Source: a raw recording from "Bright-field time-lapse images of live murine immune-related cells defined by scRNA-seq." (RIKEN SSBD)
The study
The depositors filmed single live mouse cells without labels, then isolated each with an automated cell picker and profiled it by single-cell RNA sequencing, which assigned its type. One set covers three cell lines (T cell, leukemia, hematopoietic progenitor); the other covers primary blood CD4+ T, CD8+ T and B cells.

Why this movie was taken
It is one of many recordings pairing a cell's bright-field appearance over time with its sequencing-defined type; it was not chosen for any event. This cell was assigned to the T cell line; the three lines were imaged as a mixture (inferred from the file name). Greyscale transmitted light, Nikon Ti2-E, 20x objective, one focal plane; brightness is optical contrast and depends on focus, not a reporter. There are 30 frames, 1 min apart, 0 to 29 min, in a single 32 x 32 µm field, enlarged 4x (bicubic) from 0.32 to 0.08 µm per pixel, so fine detail is limited. Contrast is fixed; no frames were dropped or averaged. The crop appears re-centred on the cell in each frame (inferred), so travel cannot be read. No treatment or stimulus is recorded; medium, temperature and substrate are unknown.

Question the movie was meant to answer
What do the shape, outline and internal bright-field texture of this cell look like over 29 min, and do they change?

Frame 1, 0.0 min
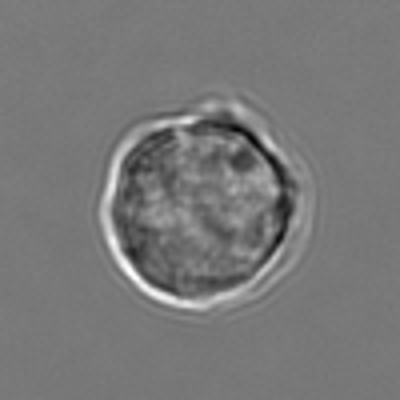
This is a single, unlabelled mouse cell of a T cell line, rounded and unattached to any neighbour. At roughly 15-16 µm across it is much larger than a resting blood T cell (typically 6-8 µm), as expected of a proliferating line that keeps making protein and membrane. In such cells a large nucleus usually fills most of the volume, leaving a thin rim of cytoplasm with mitochondria and vesicles. Beneath the membrane, an actomyosin cortex holds tension against internal pressure and rounds the cell, while local actin assembly or cortical weakening pushes out ruffles, microvilli or blebs.

Here the outline is nearly circular and mostly sharp, which fits a cortex under tension, although nothing in the image reports tension directly. It is not perfectly smooth: a low, faint protrusion about 5 µm wide sits outside an otherwise continuous edge, and could be a small ruffle or a bleb; one frame cannot separate them. The interior is mottled, with one compact dark body about 2 µm wide near the edge on the same side, probably a vesicle or lipid droplet. No nuclear border can be traced with confidence, and no condensed chromosomes are evident. The cell appears intact, without obvious shrinkage or fragmentation. With no stimulus recorded, the movie asks how much its surface and contents remodel spontaneously.

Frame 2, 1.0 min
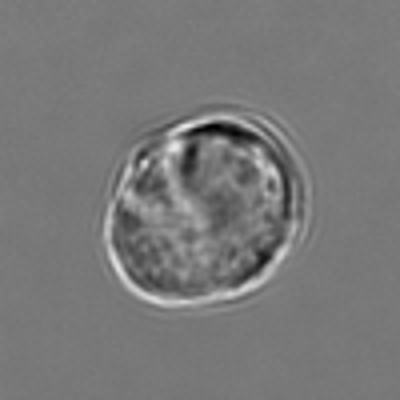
The cell is remodelling its surface within a minute. The low protrusion has gone, and that side is now a smooth, broad curve, while the neighbouring side has flattened and meets it at a shallow notch. The cell has become oval, about 16-17 by 14 µm, with only a slightly smaller outline area, so this looks like reshaping without obvious swelling or shrinkage. Actomyosin could have pulled in a bleb, or a ruffle could have folded back as its actin disassembled; both can happen within about a minute in other cells, so the loss does not tell them apart.

The interior has also changed: a pale band about 6 µm long runs inward from the notch, with a dark, elongated body beside it. The smoother region beyond the band may be part of the nucleus, and the band its edge or an infolding, but this is a guess. A fainter patch remains within about 1 µm of the original dark body's position, so a large turn in the imaging plane is unlikely. Tilting or a focus shift could still explain much of the new texture, and even the lost protrusion.

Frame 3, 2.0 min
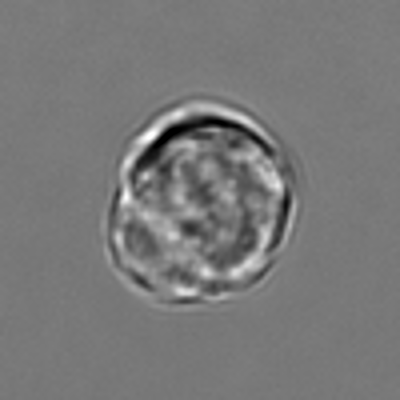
The cell keeps reshaping: the broad, smooth bulge now takes in the side that was flattened, and the notch at its margin lies about 5 µm further round. The bulge may have spread sideways as the cortex loosened from the membrane or actin pushed outward; in other rounded cells, blebs can travel round the edge like this. A rolling cell would also carry the notch round, so active spreading is not proven. The dark crescent lining the bulge has lengthened, perhaps marking organelle-poor cytoplasm, though a steep edge refracts light similarly.

The opposite margin has become gently scalloped, and its changed edge contrast suggests tilt or a focus shift. The pale band and elongated body can no longer be followed, which weakens my guess that the band was a nuclear edge. A mottled, rounded region about 11 µm wide, partly bounded by a pale arc, is now a better candidate for the nucleus. Overall width stays near 15 µm, with no clear sign of swelling or shrinkage.

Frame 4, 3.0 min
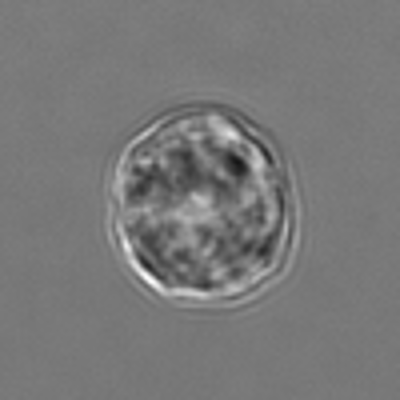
The cell has returned to a rounder, more even shape: the broad bulge and its notch have gone, leaving a nearly continuous margin with a few shallow facets. If the bulge was a bleb, actomyosin reassembling beneath its membrane could have drawn it back; in other cells a bleb expands in about 10-30 s and is retracted over 1-2 min (PMC4632591). Yet the edge contrast has changed all round, so tilting or a focus shift may account for part of this.

The dark crescent has vanished and mottled contents now reach almost to the membrane there. Organelles could have refilled that rim, but refraction at a steep edge now seems the likelier origin of the crescent. A compact dark body about 2 µm wide lies near the margin within about 1 µm of where the vesicle or lipid droplet lay at 0 min; it may be the same one, which would mean the cell has not turned far in the imaging plane. The 11 µm nuclear candidate has lost its clear boundary, so that guess weakens. The cell is about 15 by 14 µm, with an outline area some 12-16% below that at 0 min; rounding up in height or the fainter edge could explain this, so it need not mean volume loss.

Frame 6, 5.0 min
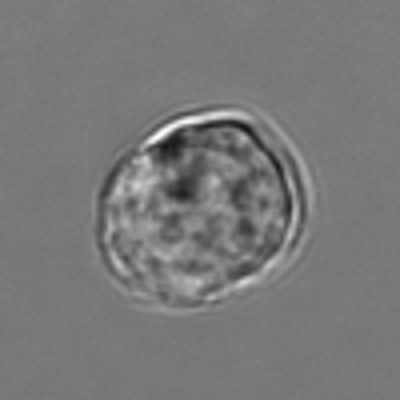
The cell has begun another round of surface reshaping, so the rounder form at 3 min was a pause rather than a settled state. At 4 min a notch reappeared, with a pale band running inward from it, much as at 1 min; by 5 min the cell has a broad, smooth shoulder that meets the older margin at a sharp step. Its outline is now slightly oval, about 16-17 by 14 µm. Actomyosin contraction may be squeezing cytoplasm toward a weaker stretch of cortex, or actin assembly may be pushing that side out.

The shoulder contains small granules, so if it is a bleb, cytoplasm has already entered it. A faint pale arc lies 2-3 µm beneath its edge; this could be leftover cortex, a membrane fold or the nuclear margin. The curved internal bands seen at 4 min are gone a minute later, and edge contrast has changed all round, so rolling or defocus probably contributes, and the longer outline need not mean a gain in volume.

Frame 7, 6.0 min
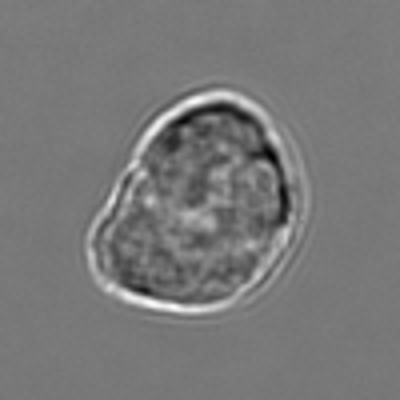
The cell has moved beyond a single shoulder and now bulges at two ends, with a shallow concave flank between them. It measures roughly 18 by 14-15 µm, its most elongated shape so far, and its outline area has grown by about 15-20% within a minute. So large a rise probably means that the cell has flattened or turned a broader face upward, rather than gained that much volume. Actomyosin may be tightening along the flank and driving cytoplasm into both ends, or actin may be pushing those ends out; T cells elsewhere change shape in both ways when they polarise. Whether this cell is polarising or just wobbling is not yet clear. One shallow indentation, without visible condensed chromosomes, is poor evidence for a division furrow.

A dark body near the margin and a fainter one deeper inside sit almost where similar bodies lay at 5 min, which is weak evidence against a large turn because the rest of the mottling no longer matches. A lobed cell tilting could therefore add to the effect. Opposite the flank, a dark cleft now bounds a domed region about 5 µm long, perhaps a membrane fold or an overlapping lobe. Granular contents reach into both ends, so neither looks like an organelle-free bleb.

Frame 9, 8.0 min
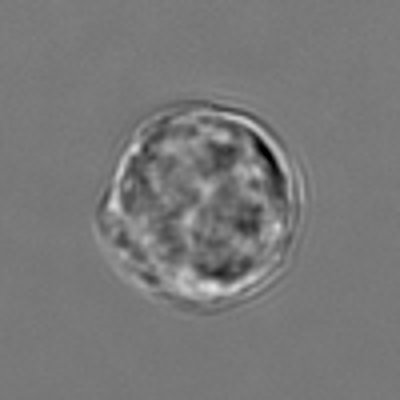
The cell has drawn itself back toward a sphere, so the two-ended shape at 6 min did not settle into lasting polarity. It did so stepwise: by 7 min the flank had filled out and one end had narrowed to a granular lobe, set off by two notches and a pale internal band. By 8 min only a low cap, roughly 10 µm long and 2-3 µm high, remains on that side of a nearly round body about 14-15 µm across. Cortical tension may have pushed cytoplasm from the lobe back into the body; the lobe may instead have tilted partly out of focus, as its edge is now faint. Dark granules in the cap make an organelle-free bleb unlikely.

The outline kept its orientation from 6 to 7 min, so a large turn in the imaging plane is unlikely in that minute. The dark margin opposite the lobe is no guide, because a similar dark edge has recurred on that side since 0 min under unrelated shapes and is probably optical. The mottling cannot be matched from one minute to the next, so tilting or rolling out of plane stays possible. The indentation did not deepen, further weakening the case for division. The interior has been coarser since 7 min, perhaps at another focal level; its pale branching lines could be gaps between organelles or nuclear folds.

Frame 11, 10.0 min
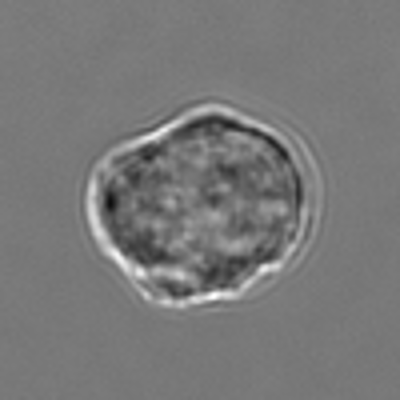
The cell's return toward a sphere was brief: by 10 min it has stretched to about 18 by 15 µm and its margin has become angular, with straight to slightly concave stretches between blunt corners. At 9 min the low cap has gone and a knob about 4-5 µm wide stands near one end of where it lay. A minute later the protrusion there is about 8 µm wide, with mottled contents and a pale band across its base. Cytoplasm may be flowing into a stretch of weakened cortex as the neighbouring cortex pulls flat, or actin may be widening a ruffle. A membrane fold could also explain the band.

Across the cell, a new corner and flattened flank suggest that tension is redistributing around the cortex, not just at the knob. Repeated activity on the cap's side hints at a favoured sector, but does not establish polarity. The pale branching lines have gone as edge contrast changed, which weakens the nuclear-fold reading and favours a focal effect. Nothing in the larger outline suggests shrinkage.

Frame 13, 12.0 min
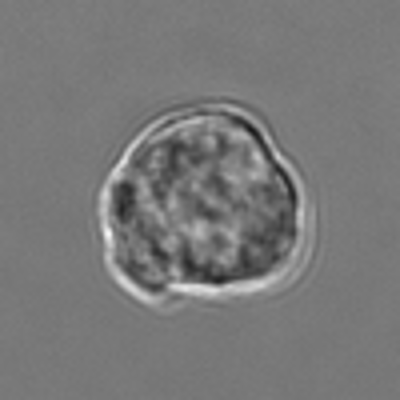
The cell has relaxed the angular form seen at 10 min and redistributed its bulging round the edge. By 11 min the outline is rounder, and the flattened flank across from the sharply stepped protrusion has become two curves meeting at a notch; by 12 min that notch has given way to a broad, smooth dome. A pale arc lies about 1 µm beneath the dome's edge. Membrane may have lifted from the cortex there, with pressure spreading the bulge sideways, but a fold or edge refraction could look similar.

The older protrusion persists as a granular lobe. Its step moves by only about 1-2 µm between 11 and 12 min while its other end blends into the cell's side, which argues against a large turn in the imaging plane and supports a repeatedly active sector. Local contraction may be maintaining the step. The dome and a new shallow concavity elsewhere show activity beyond that sector, so stable polarity remains unproven. The cell is about 16 µm across, without obvious volume loss; its coarser interior may partly reflect focus.

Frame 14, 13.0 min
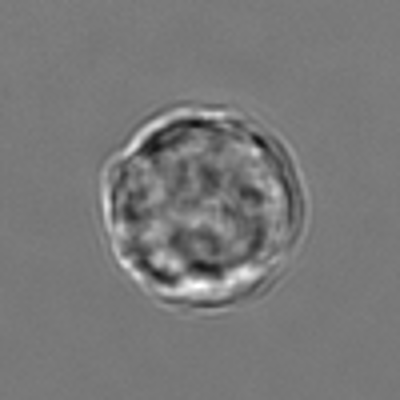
The cell has rounded up again within a minute, to about 16 µm across, but local steps remain. The sharp step beside the granular lobe has gone, so any contraction holding it did not last. A smooth convex margin now bridges the lobe and the formerly flat side. A pale crescent about 10 µm long and up to 2 µm deep lies inside this margin, roughly where the old edge ran, with dark granular material stopping short of it. Membrane may have lifted off the cortex to form a shallow, organelle-poor bleb, or a thin actin-driven lip may have spread; a tilted edge could look similar.

The concavity on the far flank has also filled out, while the dome has lost its pale inner arc and now meets the lobe's other end at a new notch. A fainter dark patch lies within about 1 µm of the lobe's earlier dark body, but in such mottled contents one matching patch is only weak evidence against rotation. Changed edge contrast suggests that focus or tilt contributes, so the wider outline is not evidence of swelling.

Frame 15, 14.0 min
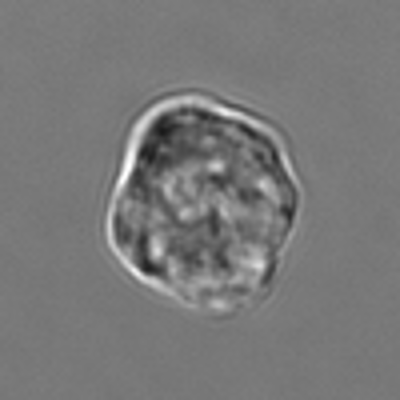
The cell has left its rounded state again and become lobed: cortical tension has probably become uneven, so some stretches pull flat while others yield. The dome next to the granular lobe now stands out more, and the sharp notch between them has opened into a broad, shallow saddle. Shallow concavities have also appeared on the dome's other shoulder and further along the far flank, with a blunt corner between them. The cell measures about 17 by 15 µm, which need not mean added volume.

Where the pale crescent lay at 13 min, mottled material now reaches almost to the edge of a blunt end about 6-7 µm wide. Cytoplasm may have entered a shallow bleb, but this edge is faint, so tilt or defocus could also have erased the crescent. The mottling is no more like that at 13 min than like unrelated moments, so no organelle can be followed and the cell may have rolled or tilted as it reshaped. With bulging at several sites, a single stable axis of polarity remains unsupported.

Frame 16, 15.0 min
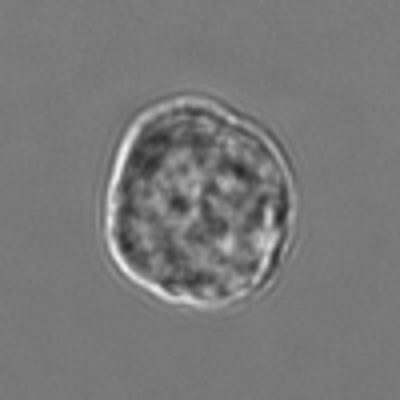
The cell has smoothed its outline within a minute without losing its overall form: it is still oval, about 17 by 15 µm, with its long axis and dome in nearly the same place. Cortical tension has probably become more even: the broad saddle between dome and granular lobe has filled to an almost straight margin, and the far flank is convex again. The lobes at 14 min have thus flattened rather than moved. Because the outline matches so well, a large turn in the imaging plane is unlikely; the dome's other shoulder also keeps a small notch in nearly the same place.

Between the far flank and the blunt end, the cell now carries a thin dark rim about 7-8 µm long and 1 µm wide, set off by a pale inner line. This could be a shallow bleb, a thin actin-driven lip or a membrane fold; a tilted edge could mimic all three. The blunt end's edge has sharpened while most internal texture has changed, including the lobe's dark body fading, so part of the remodelling may be focus. The smaller outline does not establish volume loss.

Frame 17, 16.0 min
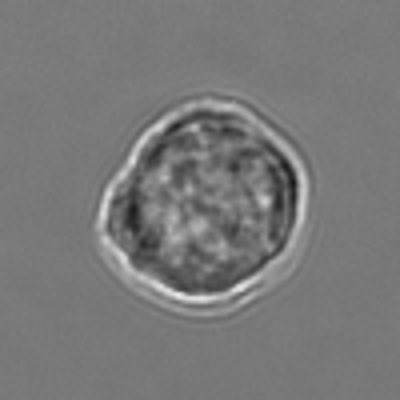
The cell has become uneven again after rounding up. A cap about 6-7 µm wide now stands roughly 2 µm proud of the side opposite last minute's thin rim, between a shallow notch and a flattened flank. Cortical contraction has probably pulled the neighbouring stretches flat and pushed cytoplasm into a weaker patch, although actin assembly could also lift the cap. A dark band crosses its base without following the outer edge, so it may be retained cortex, a fold or crowded organelles rather than simple edge refraction. Faint contents within the cap argue against an empty bleb.

On the other side, the rim has given way to nested arcs about 7 µm long and up to 2 µm beneath the margin. With the band, they flank a mottled region about 11 µm wide, modestly reviving the nuclear candidate from 2 min. Fringes have changed around most of the cell, however, so focus or tilt probably contributes to the arcs and altered texture. At about 16-17 µm across, the cell shows no clear volume loss.

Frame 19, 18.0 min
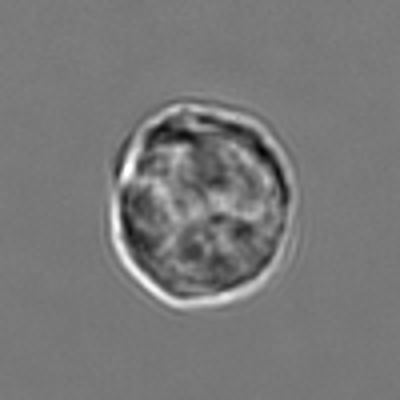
The cell has absorbed the cap and then swung its long axis by roughly 70 degrees, though it is only slightly elongated at either time. By 17 min the cap's notch had filled out, giving a smooth oval about 17 by 15-16 µm. The dark band stayed about 2 µm beneath the margin, which fits a fold or retained cortex reconnecting with the surface. By 18 min that band has gone, and the former cap's side is flatter, making the cell about 14 by 15-16 µm. Cortical tension has probably drawn that side in while other stretches yielded, though tilting of an uneven cell could do the same. A dark crescent lies along roughly the same sector at 17 and 18 min, but dark edges have recurred there since 0 min under unrelated shapes, so it says little about rotation.

Next to a new indentation, a straight margin and thick dark band suggest another contracting or folded stretch. The interior has abruptly become coarse, with pale branching lines as at 8 min and a dark arc bounding a region about 6-7 µm wide. This could be a nuclear lobe or crowded organelles, but so sudden a change more likely reflects focus or tilt, and the 11 µm nuclear candidate weakens again.

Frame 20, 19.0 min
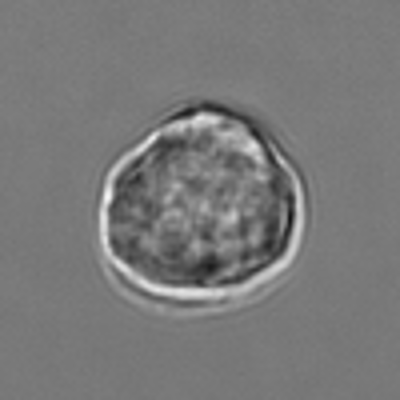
The cell has spread sideways again and now tapers to a blunt dome about 9 µm wide, so the narrower shape at 18 min lasted no more than a minute or so. It measures roughly 16 µm across by 15-16 µm. Cortical tension has probably tightened along the two flattened to slightly concave shoulders beside the dome, pushing cytoplasm into the dome and the wider opposite end. The indentation and thick dark band from 18 min have gone, so any contraction or fold there was short-lived.

The dome's edge contrast is reversed relative to the rest of the margin, so it probably lies at another height, and tilt could explain part of the taper. At the wide end, a faint second outline lies about 1 µm outside the main edge; this could be a thin lip, a shallow bleb or a defocused overhang.

The coarse branching pattern has given way to fine mottling within a minute, strengthening the focus or tilt explanation over nuclear lobes. A faint ring about 2-3 µm wide could be a vacuole or nucleolus, but one frame cannot establish either.

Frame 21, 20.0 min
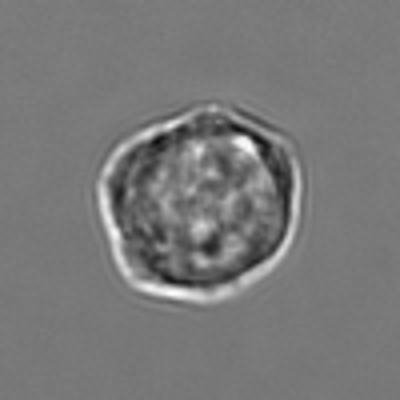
The cell has filled in the two shoulders beside the dome, leaving only a low peak where the dome was. Its margin is now polygonal, with nearly straight stretches between blunt corners, while width stays near 16 µm. Cortical tension has probably spread to several short, taut stretches as cytoplasm flowed back into the shoulders. The wide end's faint outer outline has gone, so any lip or bleb there was short-lived.

On the shoulder that filled out most, a smooth internal arc now lies about 1-2 µm beneath the membrane, separated from it by a dark crescent. It runs close to the dome's former edge, so it may be retained cortex under newly advanced membrane, or a fold. It also bounds a mottled region about 12 µm wide, modestly reviving the nuclear candidate, though the dome's reversed edge contrast has gone, so focus or tilt contributes.

The possible vacuole or nucleolus ring has vanished, weakening both readings. A compact dark body lies about 1-2 µm deeper than a similar patch did, but its identity is uncertain.

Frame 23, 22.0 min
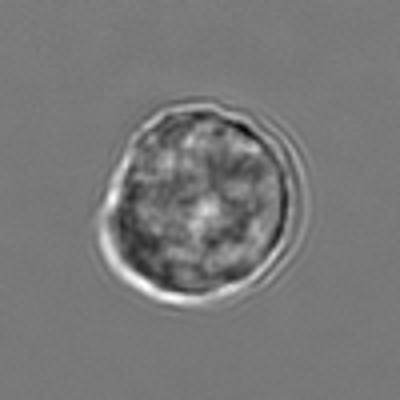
The cell has rounded its angular margin unevenly. By 21 min the low peak had broadened into a dome about 8 µm wide, with a sharp notch at one shoulder, and a second notch had opened further along that flank. By 22 min the first notch has smoothed into a sloping margin, while the second persists as a shallow dent within about 1-2 µm. Pressure has probably spread the dome sideways as cortical tension at the first notch eased, though a ruffle settling could look similar.

On the opposite side the cell has shown a double boundary since 20 min, and by 22 min a smooth strip 1-2 µm wide lies outside the inner line over a long arc. A thin lip or shallow bleb beyond a retained cortex could look like this. However, similar faint parallel lines appeared on this side at 0, 10-11 and 17 min under unrelated shapes, and always where the edge is dimmest, so edge fringes are now the likelier source. The inner arc therefore probably marks the main body's edge, weakening the nuclear reading I gave it at 20 min. The abrupt coarsening inside again suggests focus or tilt.

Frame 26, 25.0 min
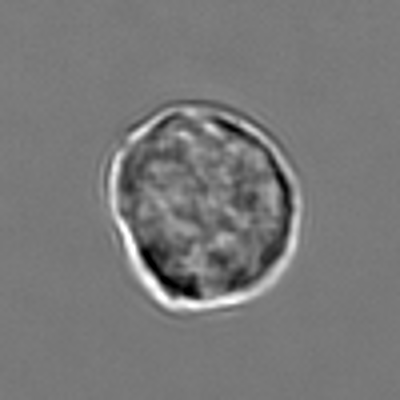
The cell has again shifted its bulge from one stretch of margin to the next. By 23 min the shallow dent had gone and a small corner stood out below it; by 24 min this had become a broad, granular lobe about 7-8 µm wide, between a straight flank and a flattened base. By 25 min the lobe's margin has drawn in by about 1.5 µm to a straight flank, while the stretch above has bulged by about 1 µm. Local contraction probably squeezed cytoplasm sideways into a yielding neighbour. A thick dark wedge behind the new straight flank may be a membrane fold or gathered cortex, though steep-edge refraction is possible and rolling could have carried the lobe round.

Across the cell, the faint outer strip narrowed by 24 min and is now a single edge. A lip or shallow bleb could have merged with the main body, but the rim has sharpened over most of the cell at the same time, so a focus change is the simpler explanation. The cell remains intact at about 15-16 µm across.

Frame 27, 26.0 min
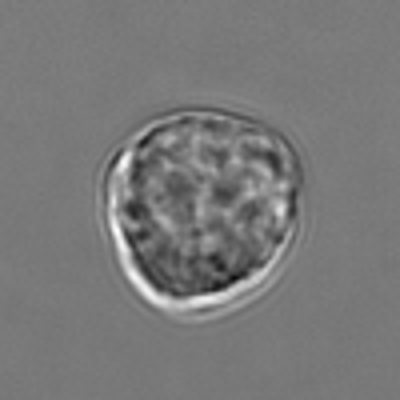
The cell has broadened at one end and tapers toward the other, so the straight flank from 25 min was another short-lived state. That flank now curves slightly outward, while the margin on the opposite side of the narrow end has flattened and drawn in by about 1 µm. Cortical tension has probably shifted there, pushing cytoplasm toward the wide end, whose far shoulder has advanced by about 1 µm. The thick dark wedge has gone although the edge there moved little, so refraction now seems likelier than the membrane fold or gathered cortex I suggested.

The neighbouring bulge persists as a shallow swelling about 5-6 µm long, set off by a notch and a pale strip 1-2 µm wide. It could be a shallow bleb, lip or overlapping fold. The mottling matches that of the previous minute better than in most steps, which mildly favours real reshaping over a large tumble here. The far shoulder's edge has faded, so tilt or focus still contributes. Width stays near 16 µm, without clear volume loss.

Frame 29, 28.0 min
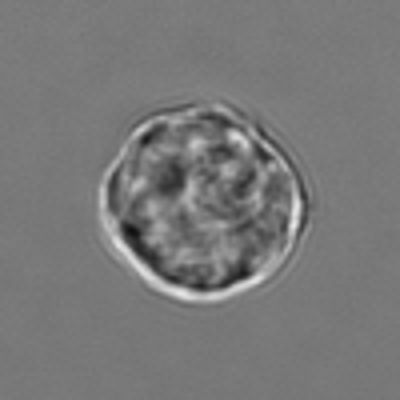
The cell has filled out its narrow end and rounded up to about 16-17 by 15-16 µm, so the taper at 26 min was another passing shape. Cortical tension has probably evened out, letting cytoplasm flow back, though tilting could contribute. Small corners remain, along with one flatter flank lined by a dark band.

At 27 min the cell carried a smoother dark rim, up to about 2 µm deep, outside pale arcs along much of its wide side. By 28 min mottled contents lie close to most of that edge. A thin lip or shallow bleb may have filled or drawn in, but a changed focal level could erase the rim just as quickly. The low swelling seen at 26 min blended into the rim and is distinct again in nearly the same sector, about 5-6 µm long with a faint line beneath it. This could be a recurring soft or folded patch, but neither the outline nor the mottling can be matched across these two minutes, so rotation is not excluded.

A newly visible rounded area, 6-7 µm wide and partly bounded by pale arcs, could be a nuclear lobe or clustered organelles; one frame cannot decide.

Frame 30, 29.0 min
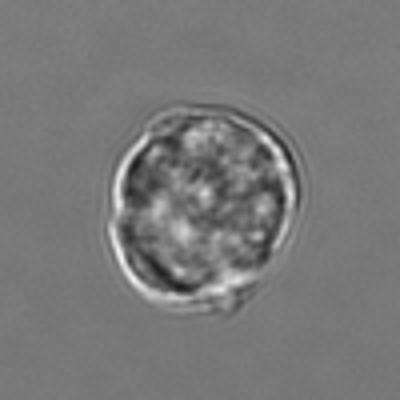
The cell has started another round of local bulging, so the rounding at 28 min did not last. The straight flank lined by a dark band now curves outward as a lobe about 7 µm long, bounded by a new notch. The dark band lies 1-2 µm beneath its edge, which fits membrane advancing beyond retained cortex or a fold. Nearby, a knob about 2-3 µm wide rises beside a slightly concave flank, with a pale band across its base; cortical contraction may have squeezed out a small bleb, or actin may have raised a ruffle. The earlier low swelling has smoothed away and a faint cap lies further round, so rolling remains possible and a fixed soft patch is less likely.

The rounded nuclear-lobe candidate has vanished, weakening that reading. Over 29 min, the cell remained intact and roughly 14-18 µm across, repeatedly reshaping its surface without lasting polarity or visible division; internal texture changed too much with focus or tilt to establish organelle rearrangement.

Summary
This T-line cell repeatedly changed shape without settling into one form. In such cells, an actomyosin cortex under tension rounds the body. Where the cortex weakens or detaches, pressure can push out blebs; actin assembly can raise ruffles. Either could drive the bulges seen here, and the movie cannot separate them. In other cells a bleb expands in about 10-30 s and retracts over 1-2 min (PMC4632591), so one frame a minute can miss whole events.

The cell began nearly round with one low protrusion (0 min), which was gone by 1 min. It became two-ended and about 18 µm long at 6 min, when its outline area jumped by 15-20%, then drew back toward a sphere by 8 min. A granular lobe grew from about 10 min and lasted several minutes. The cell rounded at 13 min, became lobed at 14 min and smoothed to an oval at 15 min. Later it was polygonal (20 min), shifted a bulge to neighbouring margin (24-25 min), rounded (28 min) and formed a new lobe and knob (29 min). It stayed intact, without visible division, fragmentation or lasting polarity.

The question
The movie answers this partly. It is clear on outline: the cell is roughly round and 14-18 µm across, and its margin changes within a minute between smooth, lobed and angular forms. Frames at 0, 6, 14, 20 and 29 min show the range; 12-14 min shows the speed. Most outlines resemble the one a minute earlier no better than unrelated ones; 6-7, 11-12 and 14-15 min are exceptions. Some apparent reshaping could still be tilt or rolling.

It is weak on the interior. Texture is mottled throughout, with abrupt coarsening (7, 18, 22 min) that focus or tilt may explain. In most steps the mottling matches the previous minute no better than chance. Nuclear candidates never persisted, and real organelle movement cannot be established. Volume and migration cannot be read.

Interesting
1. The cell alternates between rounder and lobed states (12-15, 26-29 min). Cortical tension may be unstable, rather than building a stable front and rear; in primary T cells, partial loss of Arp3 lowers cortical tension and brings on blebbing (PMC7028084). Confidence is moderate for the reshaping, low for the mechanism. Test: actin and myosin reporters at seconds per frame, with myosin II or Arp2/3 inhibitors.

2. Some margins show a smooth strip outside an inner line (13, 20-22, 27 min), while other bulges contain granules (10-14, 24 min). The strips could be shallow blebs or thin lips, but double outlines favour the side where the edge is always dimmest, so many are probably optical fringes. Confidence in blebs there is low. Test: membrane dye, F-actin reporter and nuclear stain in rapid z-stacks.

3. The cell's contents are rarely traceable for even a minute (0-1, 3-5 and 25-26 min are the best matches). One-minute sampling alone does not explain this: another cell of the line, filmed the same way, kept a dark granule and a nucleolus-like ring recognisable for minutes, though a third was as untraceable as this one. The cell may be loosely held and tumbling, drifting in focus or churning inside. Confidence is moderate for the loss of pattern, low for its cause. Test: uncropped z-stacks with surface-bound beads and a nuclear stain, on adhesive and non-adhesive substrates.

